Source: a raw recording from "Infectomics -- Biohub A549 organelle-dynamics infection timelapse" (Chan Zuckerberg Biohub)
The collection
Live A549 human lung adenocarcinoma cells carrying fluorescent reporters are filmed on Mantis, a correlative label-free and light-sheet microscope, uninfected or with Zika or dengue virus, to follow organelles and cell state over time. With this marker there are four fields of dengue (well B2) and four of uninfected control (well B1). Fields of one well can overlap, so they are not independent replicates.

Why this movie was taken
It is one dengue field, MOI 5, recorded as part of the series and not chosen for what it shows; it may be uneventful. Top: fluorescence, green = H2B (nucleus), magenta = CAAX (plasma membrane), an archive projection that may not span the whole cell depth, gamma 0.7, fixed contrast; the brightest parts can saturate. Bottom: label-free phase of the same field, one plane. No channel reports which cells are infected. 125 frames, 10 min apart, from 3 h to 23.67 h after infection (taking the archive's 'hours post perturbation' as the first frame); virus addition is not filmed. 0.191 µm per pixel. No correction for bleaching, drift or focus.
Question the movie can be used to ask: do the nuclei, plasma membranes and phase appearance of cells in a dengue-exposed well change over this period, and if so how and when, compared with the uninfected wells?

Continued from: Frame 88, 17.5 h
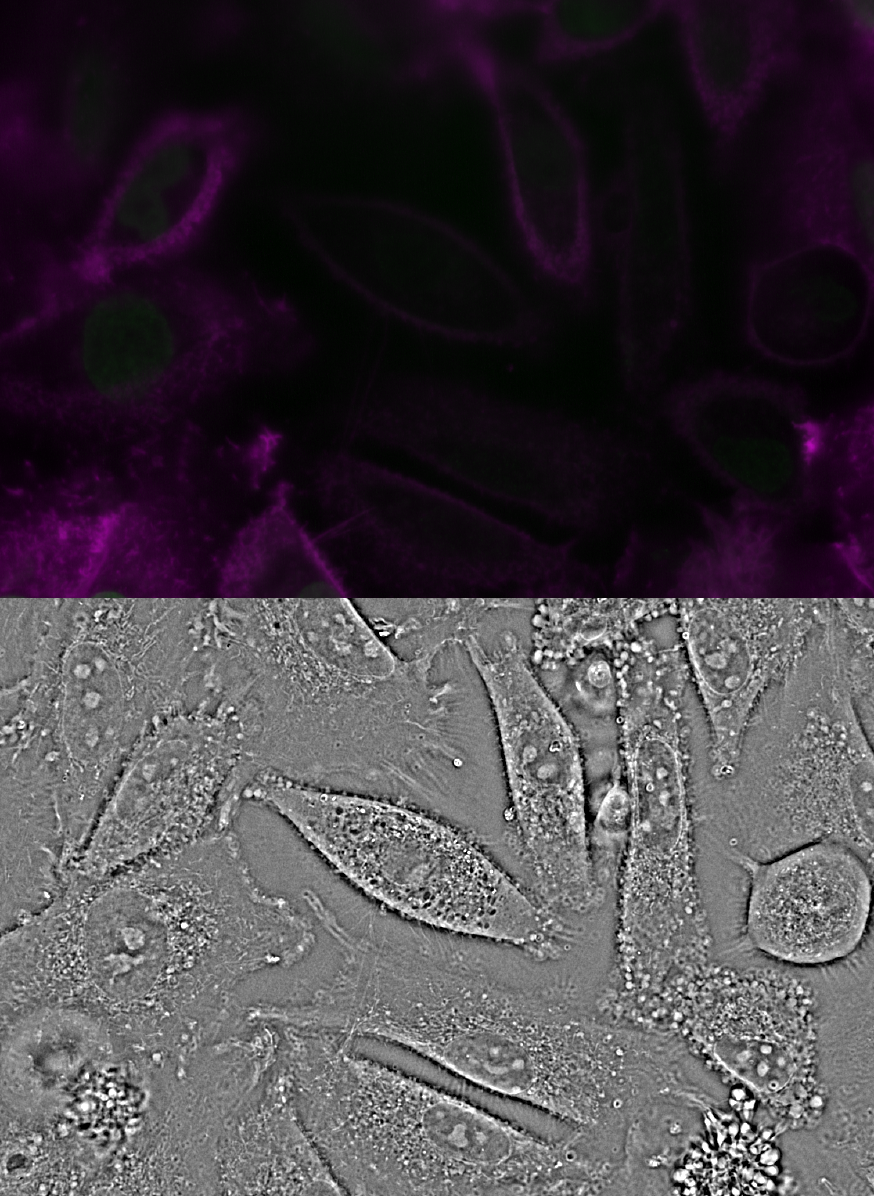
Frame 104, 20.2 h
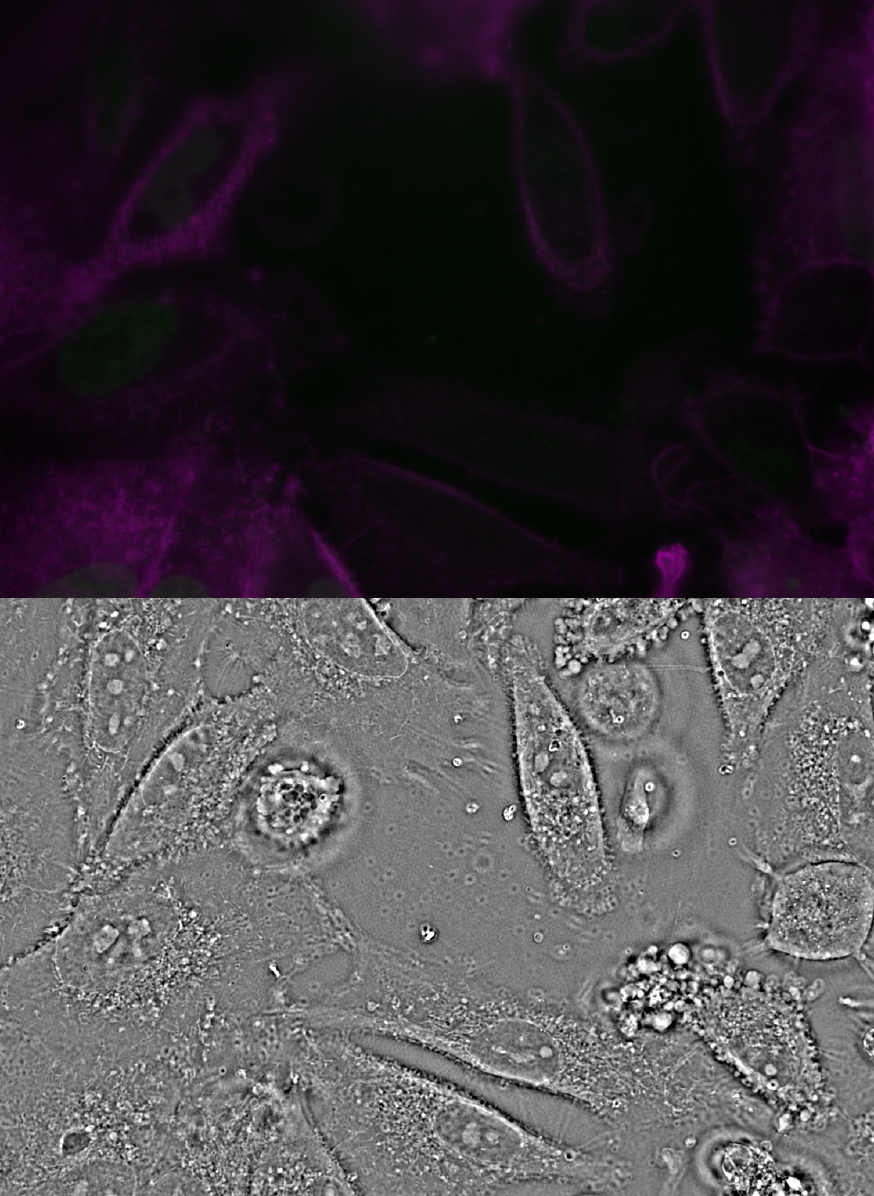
Two more cells have lost most of their hold on the substrate. The granule-rich spindle thinned at its lower tip around 18.3 h. By 18.8 h it had recoiled to roughly half its length over long retraction fibres, and by 19.0 h it was a haloed ball, about 15 µm across, that has not respread. The tall, blebbed cell kept its stretched shape until 19.8 h, then collapsed within ten minutes into a bubble cluster at its lower end. Actomyosin tension probably overcame weakening adhesions in both, slowly priming a fast recoil. Apoptosis fits the bubbling, but their H2B is too faint to show chromatin condensation. In the blebbed lower-right cell, still attached, the H2B nucleus has shrunk from about 12 to 9 µm, perhaps early condensation, though focus may contribute.

The remnant of the upper dim-reporter cell has widened to about 12 µm and turned paler, perhaps swelling as its membrane fails, or partly defocused. The rounded right-edge cell kept an uncondensed nucleus until its H2B faded from view around 19.5 h, probably as it rose out of focus, so it never entered a visible mitosis.

Neighbours that stay flat keep interphase nuclei, and little lamella has entered the newly bared substrate. The loss is selective, but uninfected fields lose cells the same way, so infection is not shown as its cause.

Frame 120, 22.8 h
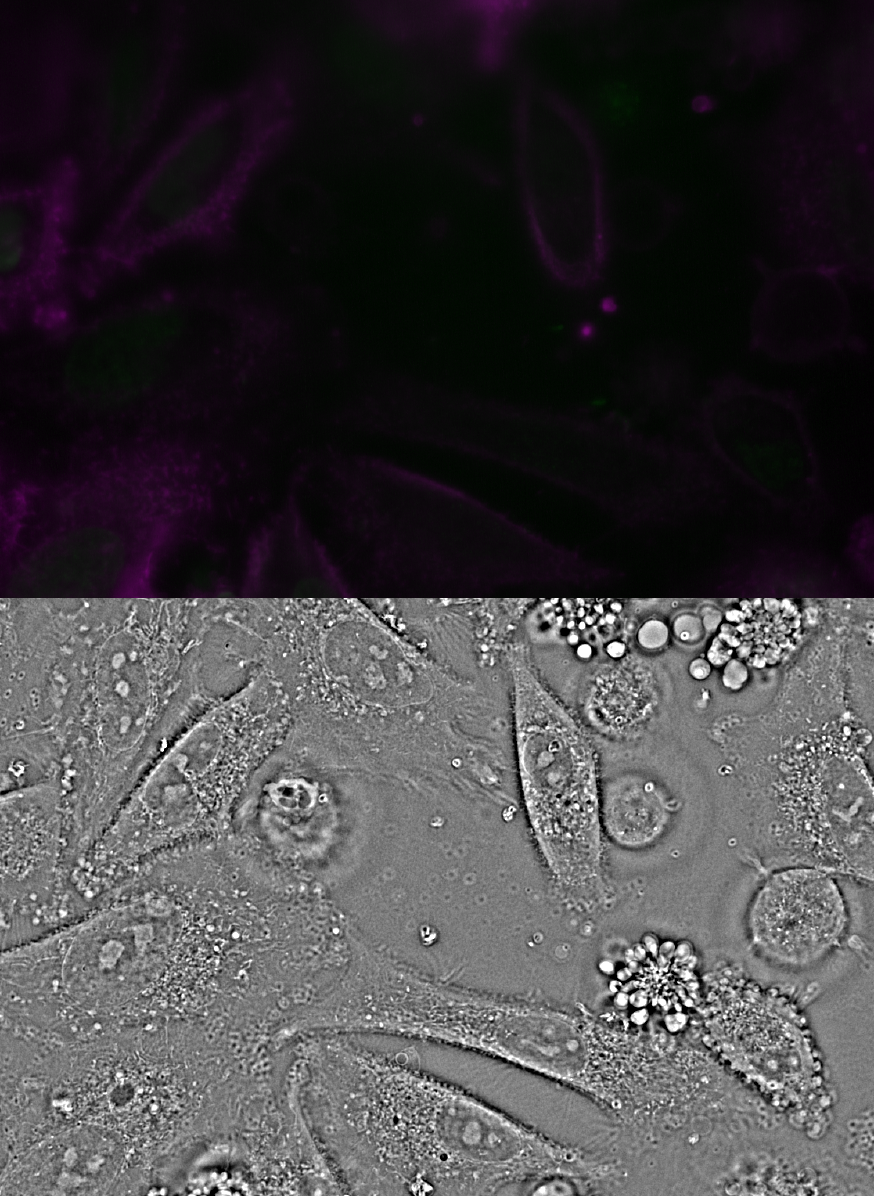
Cells are still failing one at a time, each with a long attached phase and then an abrupt collapse. The blebbed cell at the top edge broke into a bubble cluster by 20.7 h. The tapered cell to its right kept its nucleoli and shape through 22.0 h, then became a packed bubble cluster within ten minutes. Both fit apoptotic-like blebbing, in which cortical contraction drives membrane off a weakening cortex, but chromatin fragmentation is unresolved.

The earlier casualties are probably entering secondary necrosis, when the membrane leaks and water enters. The lower dim-reporter remnant swelled from a narrow, refractile body at 21.0 h into a pale sphere about 12 µm across by about 21.8 h, following its partner. At 21.3 h the partner's remnant abruptly gained a blotchy, rounded signal in the H2B channel, about 9 µm across. A leaking membrane may have changed its chemistry and unmasked reporter or autofluorescence, but the movie does not show which. Smooth blisters of about 5 µm accumulated beside the top cluster.

The rounded right-edge cell remains tethered over six hours after rounding. It rounded with an uncondensed nucleus, so slow detachment fits better than arrested mitosis. The elongated cell among the remnants keeps its nucleoli and adhesion, so loss remains selective; uninfected fields contain equivalent remnants, so dengue is unproven as its cause.

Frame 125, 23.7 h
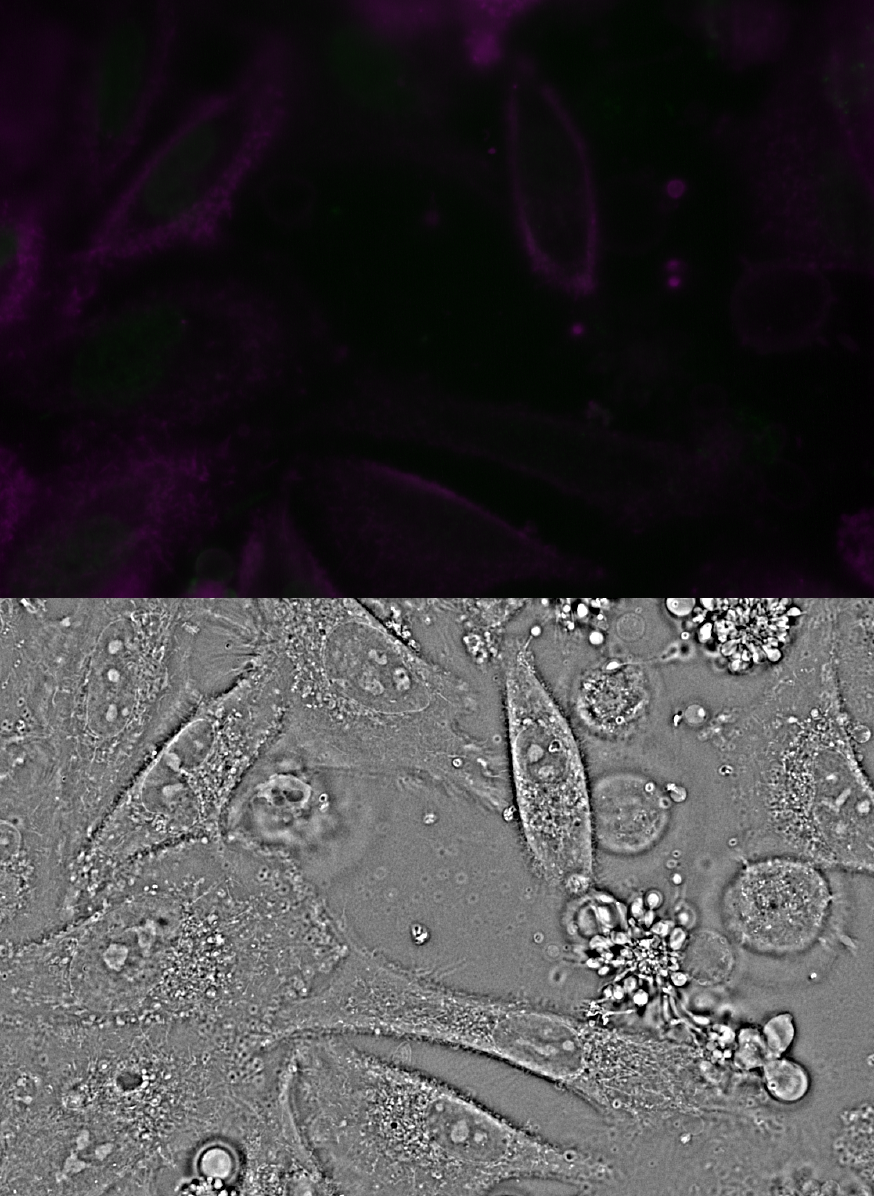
The blebbed lower-right cell, which had held on since about 12 h, has finally collapsed, again after a long attached phase. It kept its outline through 23.2 h and began to draw together by 23.3 h. By 23.5 h it was a small body ringed by blisters, and by 23.7 h it had broken into granular pieces and smooth spheres up to about 7 µm across. Its H2B went with it: an evenly filled nucleus of about 9 µm at 23.3 h became a smaller, ring-like body at 23.5 h, then a displaced, ragged arc beside a brighter speck. Chromatin drawn against the nuclear rim as the cell breaks up makes this the best-supported apoptosis in the field. The bubble cluster touching it sent out longer strands as it fell, perhaps stretched membrane tethers.

At the lower left, a sphere of about 10 µm came up from the field edge with compact H2B, brightest at 23.2 h and crescent-shaped at 23.3–23.5 h. It is probably an apoptotic body holding condensed chromatin, though its formation was not seen.

The right-edge cell remains round, and the elongated cell keeps its nucleoli but narrows at its lower tip. Flat survivors retain interphase nuclei. Uninfected fields end with similar balls, blisters and bare substrate, so this selective loss cannot be credited to dengue.

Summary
These A549 cells form a migrating epithelial sheet, held in shape by a balance of actin protrusion, actomyosin contraction and adhesion. From 3 to 5 h, lamellae advanced and withdrew within tens of minutes. A cell at the top edge, already in mitosis with condensed chromosomes at 3.0 h, divided at 3.5–3.7 h, and its daughters rebuilt interphase nuclei by 4.8 h. A blebbing cell recovered, crawled into the gap and joined the sheet by about 6.3 h. A dim-reporter cell contracted from about 4 h; from 7 to 12 h its partner and several neighbours became compact and beaded, and a spindle cell tore free at 9.5–9.7 h. The granule-rich cell spread broadly, then narrowed to a spindle by 14.8 h and recoiled into a ball by 19.0 h. Bubble clusters appeared from 15.8 h. Further collapses followed at 19.8–20.0, about 20.7, 22.0–22.2 and 23.3–23.7 h, most fitting apoptotic-like death; in the last, H2B drew into a ring. Some remnants later swelled and paled, probably as membranes failed. Flat survivors kept interphase nuclei and occupied only part of the freed space.

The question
Cells in this dengue field clearly change, but not in a way that separates them from uninfected cells. The phase appearance goes from a flat sheet (3.0, 7.0 h) to compact, beaded cells (14.8 h), then to bubble clusters, pale spheres and bare substrate (23.7 h). Uninfected fields show blebbed cells by about 10–12 h, then rounding, collapse and bare patches on a similar schedule, and their phase texture rises by a similar amount. CAAX and H2B fade in both wells to a small fraction of their starting level, H2B by about 80% within the first hour in this field, so marker level reports bleaching, not infection. In other work, A549 cells infected with dengue-2 at the same MOI looked like mock-infected cells at 28 h [PMC3966871]. A dengue contribution is therefore not excluded, but stress shared by both wells, such as light exposure or culture conditions, is the simpler reading. There is one well per condition and infected cells are unmarked, so a small difference could be missed.

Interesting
1. Doomed cells stay attached and blebbed for hours, then collapse within about 10–30 minutes, in uninfected fields too. Adhesion may weaken slowly until contraction or caspase activation wins. The timing is fairly certain, the mechanism is not. Test with a caspase-3 reporter, with ROCK or caspase inhibitors, and with wells imaged at lower light dose.

2. One right-edge cell rounded between about 15 and 16.5 h and stayed tethered and undivided to 23.7 h, while the early mitotic cell divided within about 40 minutes of the first frame. Its H2B stayed lobed and uncondensed while visible, so it looks like stalled detachment, not mitotic arrest. An uninfected field also holds a long-lived round cell. Test with brighter H2B and an adhesion marker such as paxillin.

3. An elongated cell beside several dying cells kept its nucleoli and adhesion to 23.7 h, though it narrowed. It may resist the shared stress, or simply be later to fail; one cell supports no general rule. Test by fixing at the end, staining for dengue NS3 or double-stranded RNA, and linking each cell's fate to infection.

